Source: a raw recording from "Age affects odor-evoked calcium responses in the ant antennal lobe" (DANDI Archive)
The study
The authors image odour responses in the antennal lobe of living clonal raider ants (Ooceraea biroi) and ask whether odour coding differs between young, nurse-like ants (about two weeks old) and older, forager-like ants (about two months old). Ants received five general odorants, two alarm pheromones or paraffin oil solvent; odours were at 3% or 48%.

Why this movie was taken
It is one recording of many, not chosen for what it shows. A 20-day-old clonal line B worker received 48% isopropanol, a general odorant, triggered from 2.4 to 7.4 s. GCaMP6s reports calcium in Orco-positive olfactory sensory axons in the glomeruli. Right antennal lobe, two-photon; up is lateral, right anterior, though the picture may be rotated or mirrored. Top row: mean of 4 planes 25-70 µm deep; bottom: 85-130 µm. Left: fluorescence; right: change from the mean of the first 3 volumes (dark grey none, brighter a rise, black a fall). 40 volumes, 1.21 s apart, 0 to 47.18 s; 0.385 µm pixels. Only 8 of 33 planes are used, so some glomeruli are missed. Planes are aligned in x and y only: depth shifts can cause flicker or mottling, and bleaching slow dimming.

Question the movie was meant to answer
Does calcium in the antennal lobe change around the isopropanol stimulus, and if so where, when and for how long?

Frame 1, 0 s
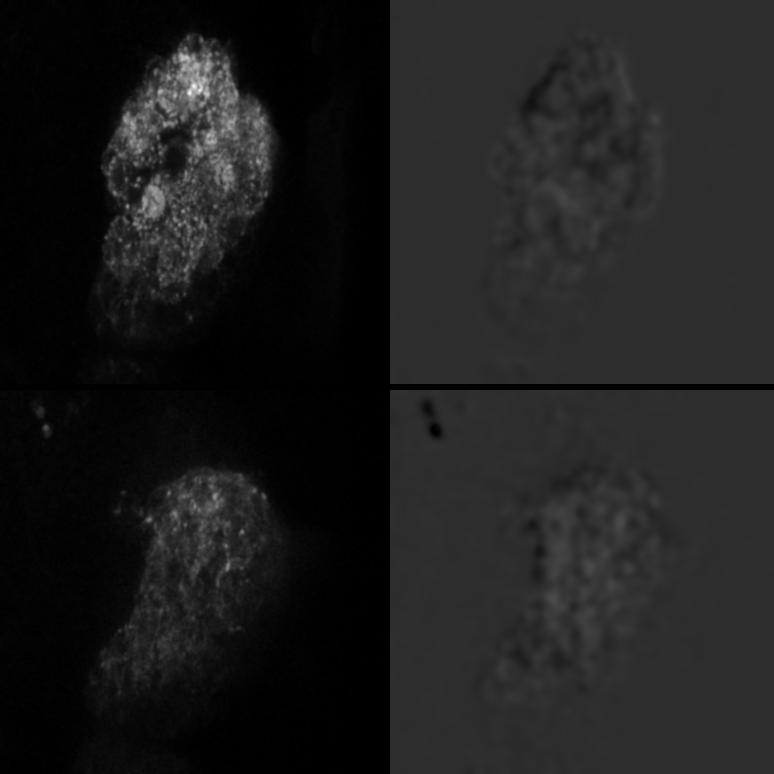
The olfactory sensory neurons of this ant send their axons from the antenna into the antennal lobe, where they end in glomeruli, compact knots of neuropil. In insects generally, each such neuron pairs one tuned odorant receptor with the co-receptor Orco, and neurons sharing a receptor usually converge on one glomerulus. Odour binding depolarises the neuron, spikes reach its terminals, and calcium enters there to trigger transmitter release onto projection neurons and local interneurons. GCaMP6s reports that presynaptic calcium; the downstream neurons are unlabelled. The experiment asks which terminals isopropanol recruits, and for how long.

The lobe is now at rest, before the odour is triggered. Its superficial planes hold densely speckled axon terminals, with one compact glomerulus standing out, but resting brightness mixes calcium with indicator amount and axon density, so it need not mean activity. The unlabelled gaps probably hold tissue without Orco axons, such as tracheae or other neurites. The deeper neuropil is dimmer and more streaked, perhaps from axon bundles as well as light lost with depth. The change maps show only weak mottling without any distinct glomerular rise, and two spots outside the deeper neuropil read darker than baseline, more likely from movement or depth shift than inhibition.

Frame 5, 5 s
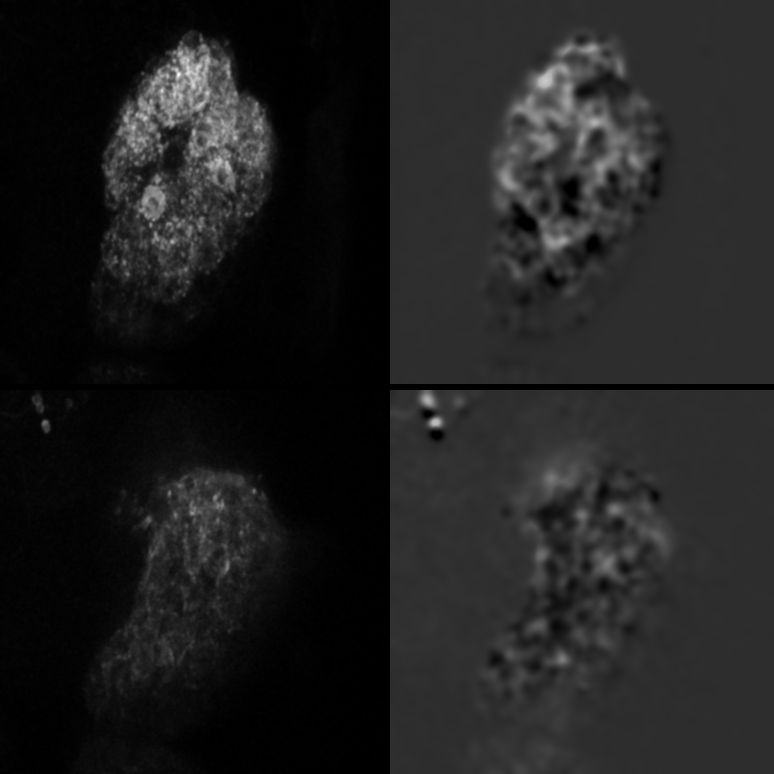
The sensory axon terminals probably begin responding to isopropanol by 5 s, 2.6 s after the trigger. GCaMP6s brightens across many superficial glomeruli, mostly in the nominally lateral part of the lobe and along its flanks, whereas at 4 s the change was still weak and patchy. The delay could include odour travel to the antenna and slow calcium build-up and indicator response. If the rise is real, 48% isopropanol is recruiting several receptor classes, perhaps because a high concentration also drives weakly tuned receptors.

The tissue has also moved, so the pattern cannot be read glomerulus by glomerulus. The compact glomerulus and a neighbour now look ring-like with dimmer cores, as another depth of each would, and rises lie beside falls. The spots outside the deeper neuropil show paired gain and loss already at 4 s, a sign of displacement. Deeper terminals show mostly mottling, with no clear response. The falls need not mean inhibition; a rise that outlasts the movement would favour calcium.

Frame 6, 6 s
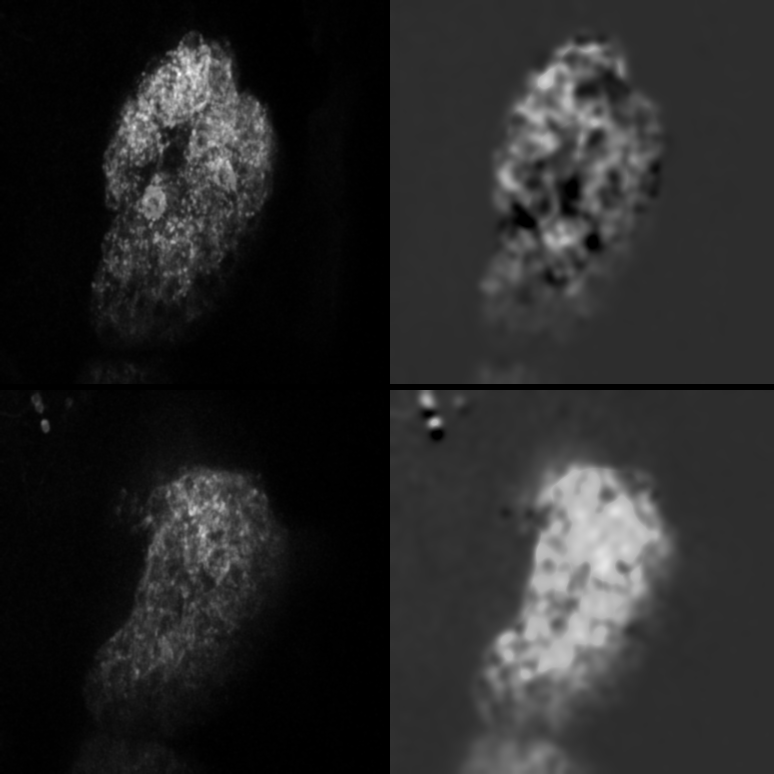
The deep sensory axon terminals now show the first clear calcium rise, about 3.6 s after the trigger with the odour still on. GCaMP6s brightens through most of the deeper neuropil within one volume, from about 5% to 75% above baseline on average and most strongly in its lateral half, replacing the mottling at 5 s. A depth shift is unlikely to give so broad a gain. Spikes from several receptor classes are probably opening presynaptic calcium channels together, although light spreading from strongly active glomeruli could blur into neighbours.

The superficial terminals gain more slowly, from about 16% at 5 s to 24% now, with new gains toward the medial end that join one in tissue just beyond the lobe. Displacement shapes the persisting mottle, but mottling alone should balance gains against losses and leave the lobe's mean level unchanged, so part of the rise at 5 s was probably calcium. In another isopropanol recording from this ant, a superficial rise of similar size begins in the same volume while the tissue stays much steadier. The response therefore probably starts about 2.4 s after the trigger, weakly in superficial terminals first. The order need not be biological, because planes are scanned in turn and odour may have arrived partway through a volume.

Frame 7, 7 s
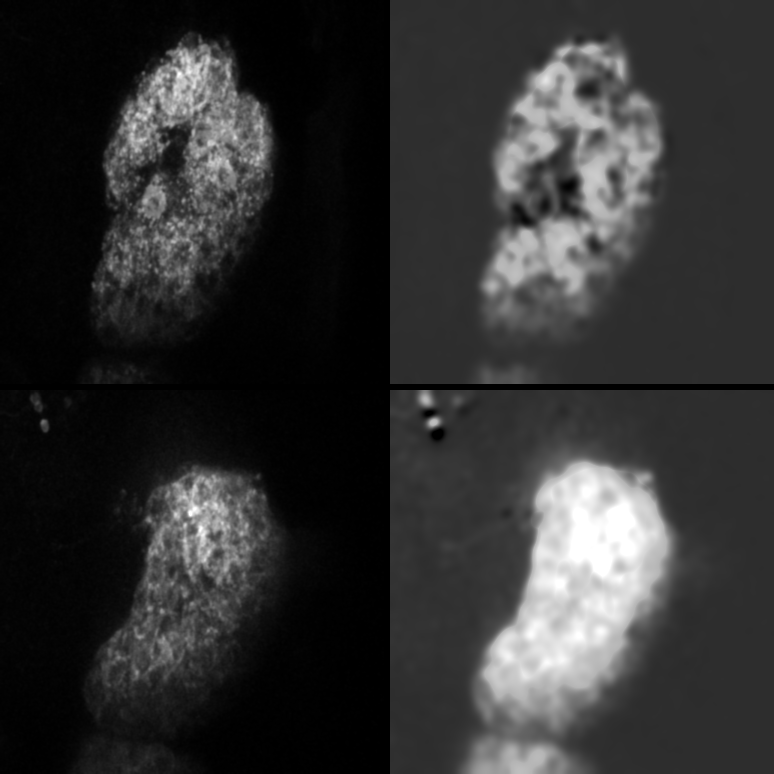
The sensory axons are now loading calcium through most of the lobe, 4.9 s after the trigger and just before the trigger ends. Deep terminals reach about 180% above baseline on average, more than twice their gain at 6 s, and fill in the patchy areas, with the strongest GCaMP6s gain within the lobe still in the core of the lateral half. Continued spiking probably adds calcium faster than the terminals clear it, while slow GCaMP6s smooths the climb. The brightest core clips in the change map, so it may hide differences between glomeruli.

Superficial terminals now climb steeply after their weak start, from about 24% to 56% above baseline, along both flanks and medially. They trail the deep steep rise by about one volume, close enough to the scan time that it need not be a biological delay. Weak recruitment of superficial receptor classes could also contribute. Falls persist around the unlabelled gap and beside the compact glomerulus, where displacement still obscures any response. Tissue beyond the medial end also brightens strongly in the deep planes; it could be the opposite antennal lobe, which would fit odour reaching both antennae. Gains this large across so many regions favour calcium over movement.

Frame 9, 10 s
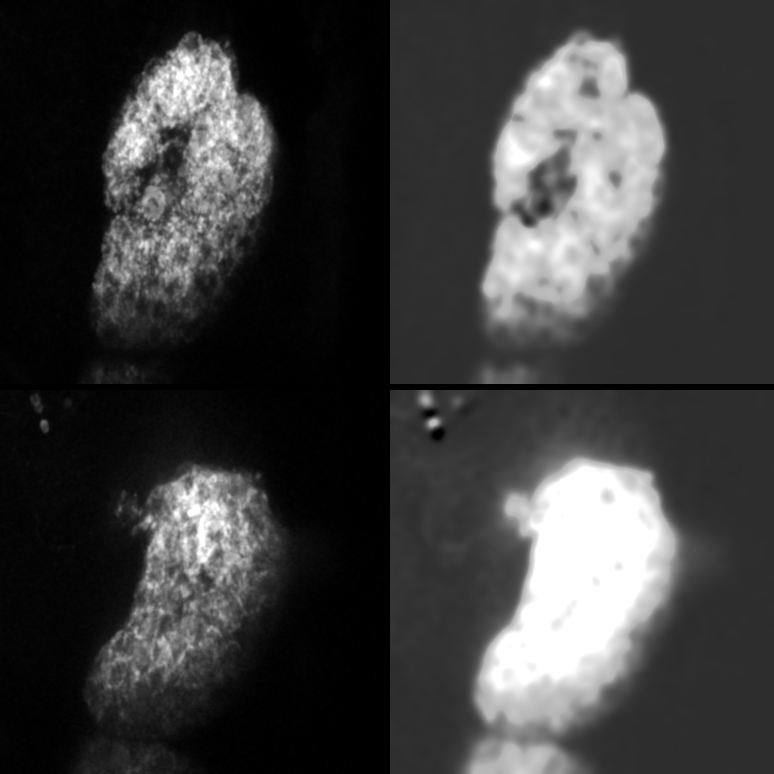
The sensory axon terminals keep gaining calcium after the trigger ended at 7.4 s, so their input probably has not stopped. The first weak rise came about 2.4 s after the trigger, and if odour delivery caused that lag, isopropanol could still be reaching the antenna until about now. Residual vapour or slow GCaMP6s could also contribute.

Superficial terminals climb through 8 s and merge into a nearly continuous rise, now averaging about 130% above baseline and strongest in one patch on the nominally posterior flank. The compact glomerulus gains only about a tenth, far less than its neighbours, perhaps from weak recruitment, although displacement or light from brighter tissue could bias so small a change. Deep terminals clip across much of the change map, yet their fluorescence itself does not, and it is still climbing, from about 270% at 8 s to 320% above baseline. They have therefore not peaked.

A small cluster beside the deep lateral neuropil joins late, faintly at 8 s and clearly now; it could be a separate glomerular group or an axon bundle. Its rise is roughly two volumes behind the neuropil beside it.

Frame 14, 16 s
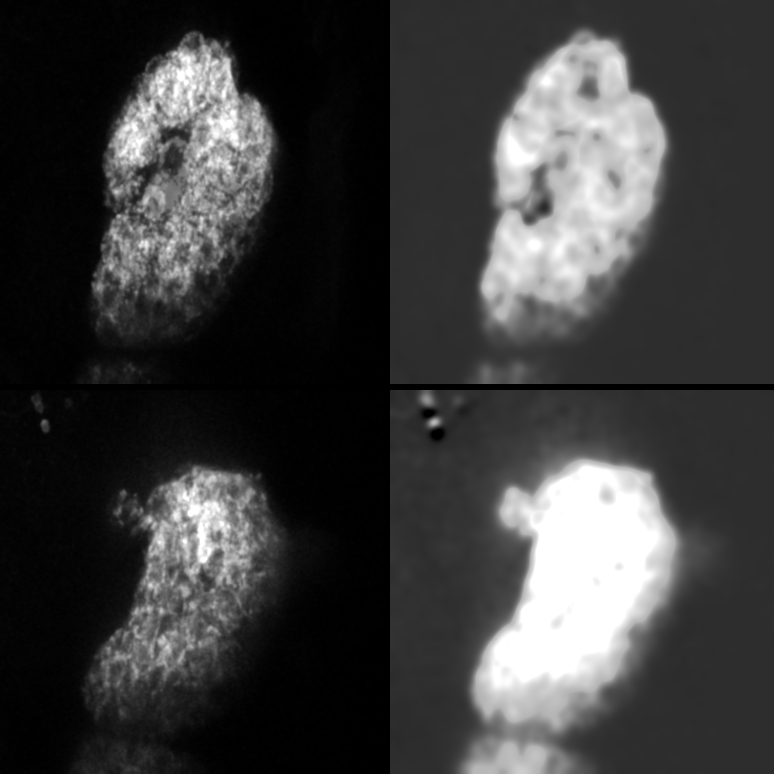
The sensory axons reach their calcium peak at about 12-13 s and are only slightly below it by 16 s, 8.6 s after the trigger ended. GCaMP6s averages about 350% above baseline in deep terminals at its peak and 155% in superficial ones, then slips to about 325% and 145%. The deep change map stays clipped, which hides this turn, but the fluorescence shows it. If the 2.4 s onset lag is delivery time, the odour should have ended near 10 s, and GCaMP6s usually decays within seconds (PMC5138832), so so shallow a decline needs another cause. In flies given cleanly ended odour pulses, positive responses of these axons in most glomeruli fall quickly after the odour (PMC5960692). Lingering isopropanol, continued receptor-neuron firing or slow calcium clearance are likelier, and these images cannot separate them.

One late change stands out. The area beside the compact glomerulus gains signal abruptly around 10-11 s and keeps it, appearing as a smooth patch unlike the speckled terminals nearby. It could be a late-recruited glomerulus, but a local depth shift could also do this. The compact glomerulus rises by only about a quarter, so it is weakly recruited at most. The small deep lateral cluster strengthens further, on a slower course than its neighbours.

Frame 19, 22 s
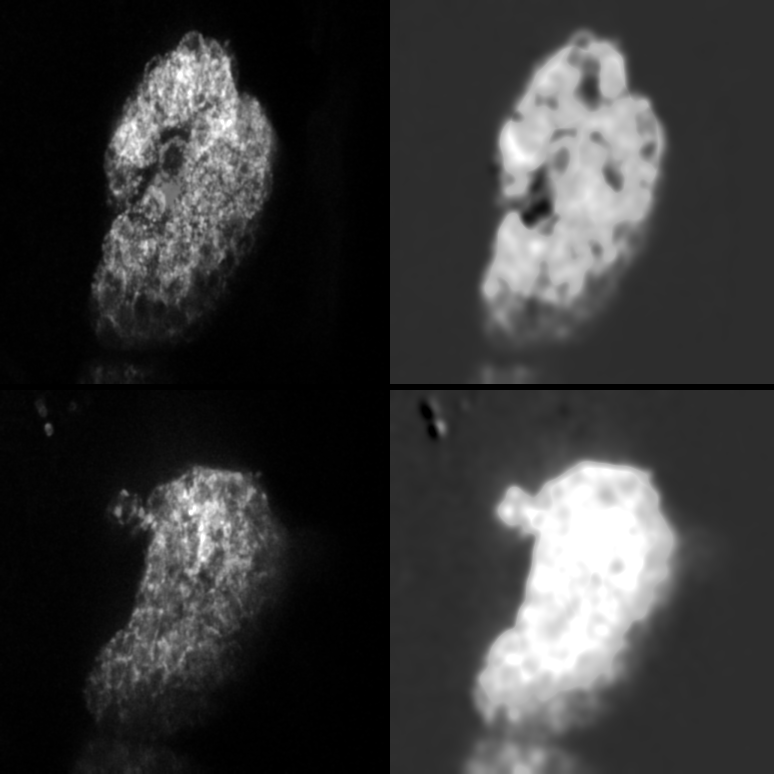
The sensory axon terminals are recovering, slowly and unevenly, though calcium is still well above baseline 14.6 s after the trigger ended. GCaMP6s falls between 16 and 22 s from about 145% to 100% above baseline in superficial terminals and from 325% to 235% in deep ones, continuing a decline that began by about 14 s. Small low-signal areas open between superficial patches that stay high. In the deep change map the terminals leave the clipped range first medially and along the margins, while the core of the lateral half stays clipped although its fluorescence is falling too. Calcium clearance is probably now outpacing entry as receptor-neuron firing wanes. Bleaching may add a little to the dimming.

The small deep lateral cluster behaves differently: it is still gaining until about 19-21 s, when its neighbours have long been falling. The strongest superficial patch, on the posterior flank, also remains high. Differences in receptor input or calcium clearance could explain this.

The tissue shifts again at 22 s: the spots outside the lobe change their gain-and-loss pattern just as the loss around the unlabelled gap deepens. That local loss is therefore not good evidence of inhibition, but the broader decline began earlier.

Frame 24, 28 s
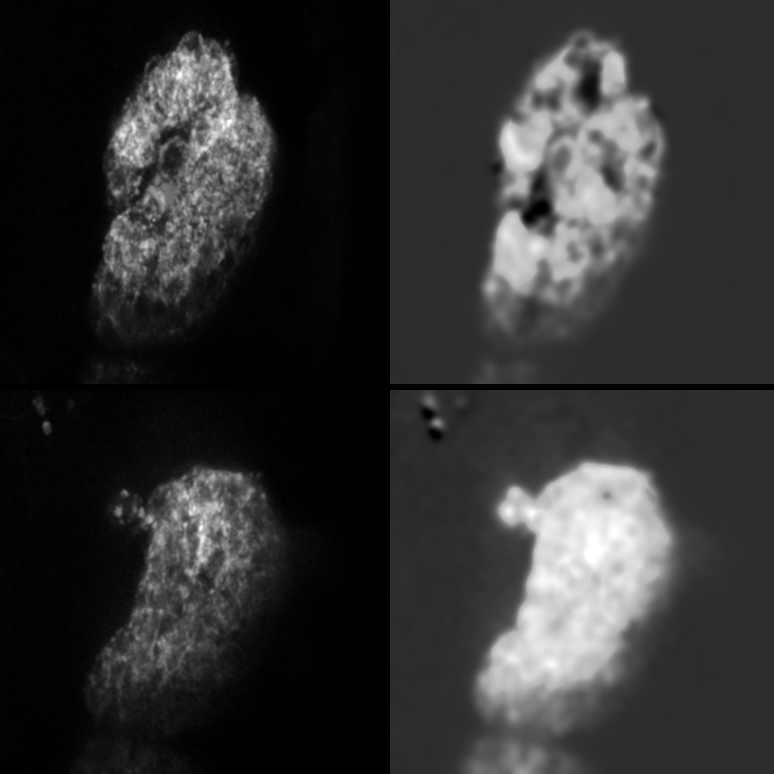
The sensory axon terminals keep clearing calcium, and unequal recovery is separating the superficial lobe into compartments, about 20 s after the trigger ended. The deep terminals recover much more evenly: by 28 s their GCaMP6s gain is a little under half its peak on average, with the lateral core, middle and medial parts all within a few per cent of one another as fractions of their peaks. The last bright part of the deep map is the lateral core because it started highest, so it need not be clearing calcium more slowly.

Superficial terminals fade fastest at the lateral tip, medially and along the anterior flank, where a third to two fifths of the peak gain remains. The posterior-flank patch and another further medial on that flank keep more than half, and the central area beside the compact glomerulus also holds signal. The small deep lateral cluster now dims too, but still keeps about three quarters of its peak gain. Such unevenness is hard to explain by uniform bleaching; longer firing or slower clearance in some receptor classes is likelier.

The spots outside the lobe shift again around 25 s, so the deepening losses near the unlabelled gap and at the lateral tip may reflect movement, and some fine mottling could too.

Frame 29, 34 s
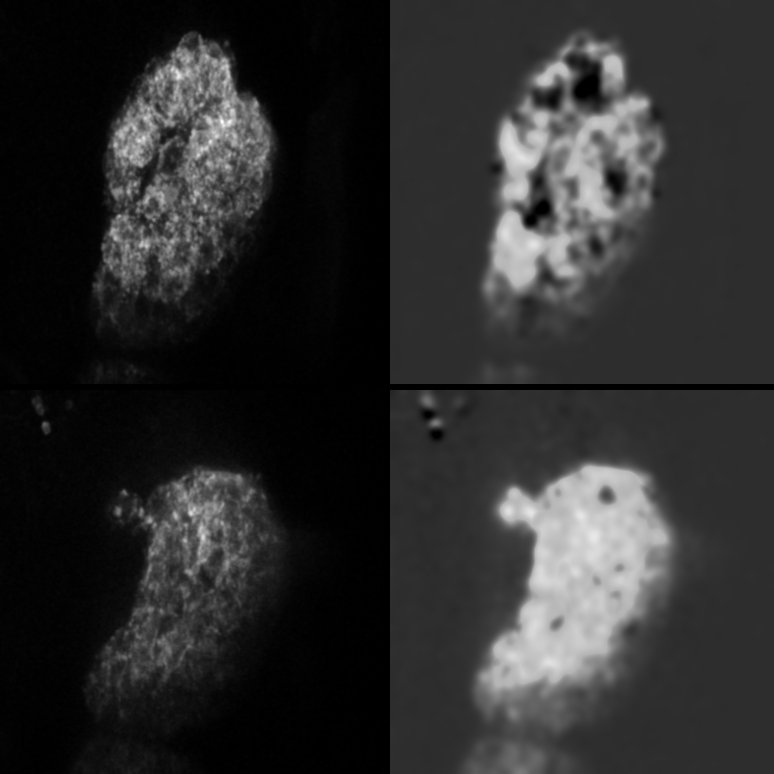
The sensory axon terminals keep clearing calcium, but the deep ones still hold a broad GCaMP6s gain, about 110% above baseline on average, roughly 27 s after the trigger ended. The deep lateral core has fallen nearly to its neighbours' level, so the early difference in response strength is mostly gone. Small, discrete low-gain spots open within the deep neuropil and one in the lateral half enlarges. They could be terminals that recover early or were weakly recruited, or slight depth changes in fine structures. The small deep lateral cluster stays far above its neighbours, at about three times baseline added, although it too is declining.

Superficial terminals break up further. The more lateral posterior-flank patch shrinks toward its outer edge, whereas the more medial patch stays high and even, probably because of longer firing or slower clearance. The smooth patch beside the compact glomerulus remains a single unit in the fluorescence while the change map around it breaks up, and it keeps over half of its peak gain.

Losses widen at the lateral tip and on the anterior side, reaching nearly a fifth below baseline at the tip. In an alarm-pheromone recording from this ant with no broad calcium rise, the superficial lobe also loses about a fifth over the same time course. Bleaching or depth drift is therefore sufficient, and inhibition is not shown.

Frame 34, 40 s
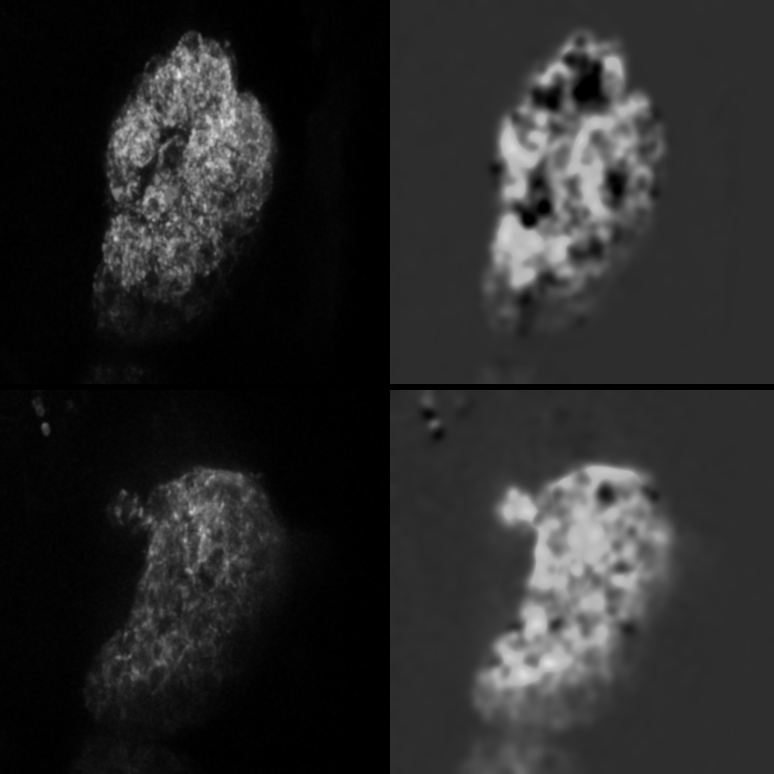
The deep sensory axon terminals continue a smooth recovery, about 32 s after the trigger ended, and modest differences between them now become visible as a mosaic. Mean deep GCaMP6s gain falls steadily from about 110% at 34 s to 64% at 40 s, with no sudden step near 35 s. The low-gain spots seem to open and join quickly because the change map becomes much more sensitive below a 75% gain, and most of the neuropil crosses that level in this interval. The underlying pattern is still real: the gain is lowest midway along the neuropil and highest medially and along the lateral rim, with the lateral core between. These patches could be glomeruli or groups of terminals with longer firing or slower calcium clearance, but their outlines are too irregular to assign to single glomeruli.

The small deep lateral cluster remains the strongest deep signal but keeps declining. Superficial terminals change less: the medial posterior-flank patch, even until now, begins to erode at its edges. The smooth patch beside the compact glomerulus has stopped falling, at a little under 60% above baseline, while the surrounding terminals recover. A structure brought into the imaged planes by a lasting local shift would do this, so its brightness is weak evidence of continuing calcium.

The steady deep decline is probably mainly calcium clearance, though bleaching or slow depth drift could deepen it. Recovery remains incomplete.

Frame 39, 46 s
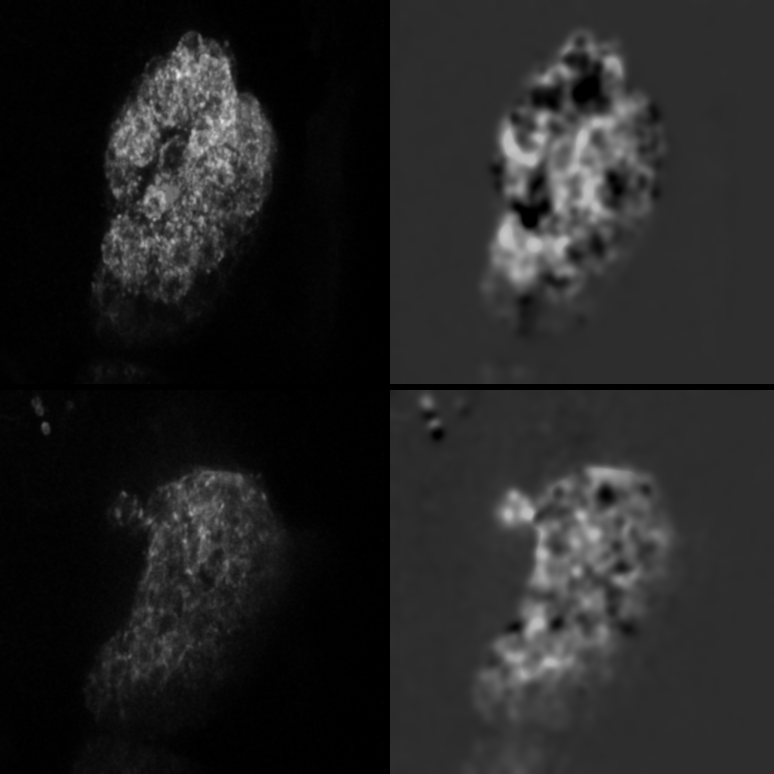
The sensory axon terminals keep returning toward rest, but some still hold calcium almost 39 s after the trigger ended. Mean GCaMP6s gain falls from 64% at 40 s to about 30% now in the deep neuropil. The lateral core breaks into small high spots, the lateral rim thins and the medial high patches shrink, as expected if clearance outpaces the remaining calcium entry. The small deep lateral cluster continues its slow decline and looks granular, yet at about 160% above baseline it retains a third of its peak gain, against less than a tenth for the neuropil as a whole. It therefore probably shares the response but follows a slower course, through prolonged firing or slow clearance.

The tissue beyond the medial end also fades alongside the deep terminals, compatible with the opposite lobe recovering too, or with blur and bleaching.

Superficial terminals lose less, from about 40% to 25%, although the medial posterior-flank patch keeps eroding and the lateral one is reduced to a crescent. The smooth patch beside the compact glomerulus stays near 60%, no longer following the decline around it. The spots outside the lobe shift again near 45 s, so the deeper loss beside the compact glomerulus does not show inhibition; the deep decline was already under way.

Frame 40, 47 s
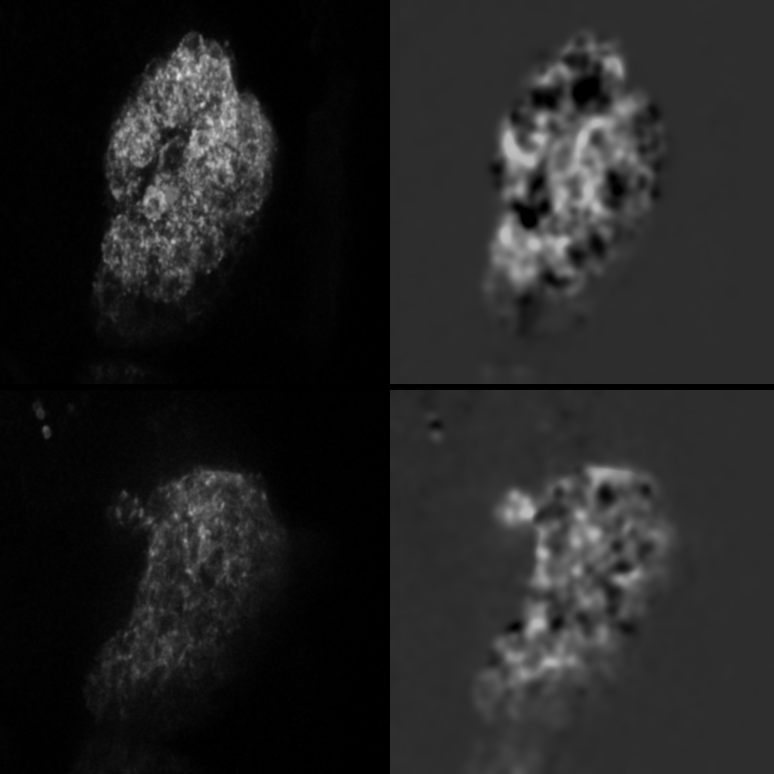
The sensory axon terminals end the recording only partly recovered, with calcium still declining at about the same pace as in the preceding volumes. Almost 40 s after the trigger ended, mean GCaMP6s gain is about 25% in the deep terminals, less than a tenth of its peak, and 22% in the superficial ones. It is clearest in the deep lateral core and rim, the medial patches, the small lateral cluster and the superficial posterior flank. Isopropanol therefore probably evoked a broad, long-lasting calcium rise, first weakly at about 5 s and strongly in the deep terminals from about 6 s, with recovery differing between regions. Lingering odour, continued firing or slow clearance could sustain it, and the recording ends too soon to show when rest returns.

The spots outside the lobe move back close to their starting pattern, yet gains and losses within the lobe barely change. They are therefore a poorer guide to lobe movement than my earlier notes assumed. The fixed superficial losses, about a quarter below baseline at the lateral tip, could reflect lasting depth shift, local deformation or bleaching, and inhibition remains unshown. Bleaching would also make the remaining gain look smaller than it is.

